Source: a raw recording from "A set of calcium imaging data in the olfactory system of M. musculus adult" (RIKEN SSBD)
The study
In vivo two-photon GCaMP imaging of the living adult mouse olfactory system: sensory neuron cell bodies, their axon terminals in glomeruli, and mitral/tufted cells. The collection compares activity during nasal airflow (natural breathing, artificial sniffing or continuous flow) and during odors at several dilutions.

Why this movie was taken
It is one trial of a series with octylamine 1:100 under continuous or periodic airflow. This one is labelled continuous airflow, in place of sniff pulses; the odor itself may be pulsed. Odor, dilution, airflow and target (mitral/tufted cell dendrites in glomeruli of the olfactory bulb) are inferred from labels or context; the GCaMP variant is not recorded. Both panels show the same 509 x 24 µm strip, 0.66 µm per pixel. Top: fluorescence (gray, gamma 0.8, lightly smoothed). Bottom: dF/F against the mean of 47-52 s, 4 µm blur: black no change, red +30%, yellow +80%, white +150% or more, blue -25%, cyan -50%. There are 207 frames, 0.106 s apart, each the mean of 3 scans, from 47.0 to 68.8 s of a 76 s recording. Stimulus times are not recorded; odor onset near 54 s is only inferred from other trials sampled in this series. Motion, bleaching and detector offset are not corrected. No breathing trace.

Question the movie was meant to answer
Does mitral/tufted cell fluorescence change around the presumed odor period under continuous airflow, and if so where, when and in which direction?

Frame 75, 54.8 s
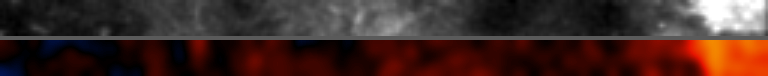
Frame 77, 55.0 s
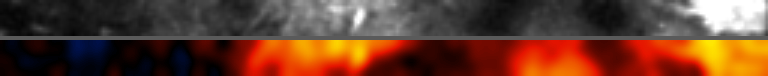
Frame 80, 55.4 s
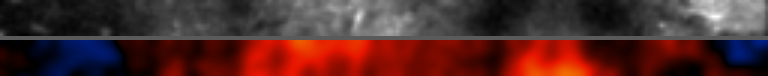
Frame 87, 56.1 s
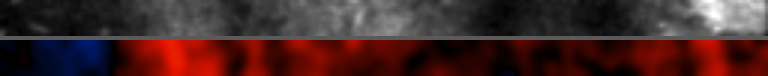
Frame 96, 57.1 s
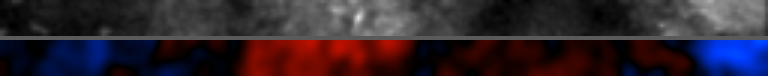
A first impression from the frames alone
A 0.6 s beat exists only during the odor response, although airflow is labelled continuous. The brightest tuft fires at 54.9 s and then re-peaks about every 0.6 s until about 60.3 s. The rhythm is absent before 54.7 s, and the peak due near 61.0 s never comes. Notes report nearly the same phase in a repeat trial. The interval equals one artificial sniff, so the likeliest cause is that the odor itself is pulsed (the background allows this). That would mean the pulses reach mitral/tufted dendrites without any flow rhythm. A network oscillation whose phase is reset by odor onset is the alternative.

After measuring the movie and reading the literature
Smell pulses probably drive a steady-airflow brain beat
In both of two trials with steady nasal airflow, one smell-processing cluster in a mouse's brain beats every 0.6 seconds only while odor is present, with the same period and number of beats as in artificial-sniff trials, probably because the odor arrives in pulses, which could not be checked directly.

The cause of this beat could not be tested directly: there is no odor, valve or flow trace and no blank trial, and the source paper could not be read. What is seen is firm; why it happens is inferred.

Mitral and tufted cells usually fire in step with sniffing, partly because moving air excites sensory neurons. Here nasal air is labelled as steady, so a rhythm during odor needs a cause. In 2 of 2 steady-flow trials the brightest tuft shows ten peaks during odor, at 0.599 and 0.598 s. In the main trial a sinusoid explains 95% of the variance during odor, against 2% before and 3% after. In 2 of 2 periodic-flow trials the same tuft beats at 0.600 s before, during and after odor. All four may come from one animal.

Display and sampling do not make the beat: unsaturated gray pixels carry it, frames are not repeated, motion at the beat period is negligible, and averaging three scans can only weaken it. The excerpt ends at 68.8 of 76 s, so absence is shown only inside it.

The likeliest cause, also preferred by the first reader, is odor pulsed once per 0.6 s (about 85%). The period agrees with the artificial sniff within error, and 4 of 4 trials have ten odor peaks ending at nearly the same time. The main rival is a small ripple in the flow that only modulates odor uptake (about 9%). Before odor, the flow-driven pattern is at most about 5% of its size under periodic flow, no larger than at some other frequencies, so a small ripple is bounded but not excluded. An intrinsic oscillation reset by onset is unlikely, as it would have to match period and count.

Some measurements do not help. A common shift of onset and beat between the steady trials, which I first used, failed at sub-frame level. A tiny 0.6 s component at the far left remains after odor in one trial only. Steady-flow peaks lag periodic ones by 0.09 and 0.15 s.

The beat is uneven across the strip: a middle tuft that swings by 0.35-0.38 with periodic flow is almost tonic with steady flow, and two regions beat weakly at other phases, in 2 of 2 trials.

Pulse-following by these cells is known at 2 Hz (PMC9145232), and clean continuous nasal air gives no slow rhythm in rats (PMC3027679). A citing paper indicates that the likely source made this comparison. This is a sound, probably designed feature of the experiment, and it scores low.

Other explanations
1. Residual 0.6 s ripple in the 'continuous' flow that modulates odor uptake (about 9%). For: gives the same period and an odor-only beat; the pre-odor flow-pattern signal ranks at 0.91 and 0.85 of other frequencies, not significant but not zero. Against: that signal is at most about 5% of the periodic-flow one. Needs a flow log.
2. Intrinsic oscillation reset by odor onset (about 4%). For: phase nearly repeats, absent at rest. Against: must equal the sniff period within about 0.5%, not damp, and stop at the same count, in 2 of 2 trials.
3. The animal's own breathing, or a faster body rhythm aliased by the 0.106 s sampling (about 1%). Against: cycle count and near-equal phase after onset in 2 of 2 trials; no trace in the tuft before odor.
4. Motion, saturation, bleaching, repeated frames (about 1%). Against; regions beat at different phases.

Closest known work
Nearest: PMC9145232 (opened, passages): mitral/tufted cells in anesthetized mice couple to 2 Hz and 20 Hz odor pulses in a near-constant external air stream (29/70 cell-odor pairs at 2 Hz), with blank trials. Same: pulse-following. Differs: electrophysiology, naturally breathing mice, so nasal flow was rhythmic. Left as new here: only the steady nasal flow and the dendritic calcium readout, which the source itself was probably designed to show.
PMC3027679 (opened, passages): in rats, continuous clean nasal air never produced a slow bulb rhythm (27 trials, 3 rats). Same: no slow rhythm under steady clean air. Differs: rat field potentials, no odor.
PMC12506969 (opened, passages): second-hand account of Iwata 2017.
PMC7378796 (opened, passages): sniff-locking in GCaMP signals, cites Iwata 2017.
PMC13330860 (opened, passages): human bulb theta reset by sniffs; bears only on the oscillator rival.
PMC8127944 (opened, three search terms, no match): plume-following, abstract only.

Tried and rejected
The sinusoid at 1.64 Hz was slightly off the period and was replaced. The claim that onset and beat shift together between the two steady trials was tested at sub-frame level and dropped. The flow-ripple test on the periodic-flow spatial pattern gave an upper bound, not an exclusion. Between-trial correlation (0.24 before, 0.77 during, -0.09 after) includes slow trend and is not main evidence. The small 0.6 s component at columns 40-120 did not repeat in phase or after odor and is left unexplained. Phases at columns 0-240 did not repeat.

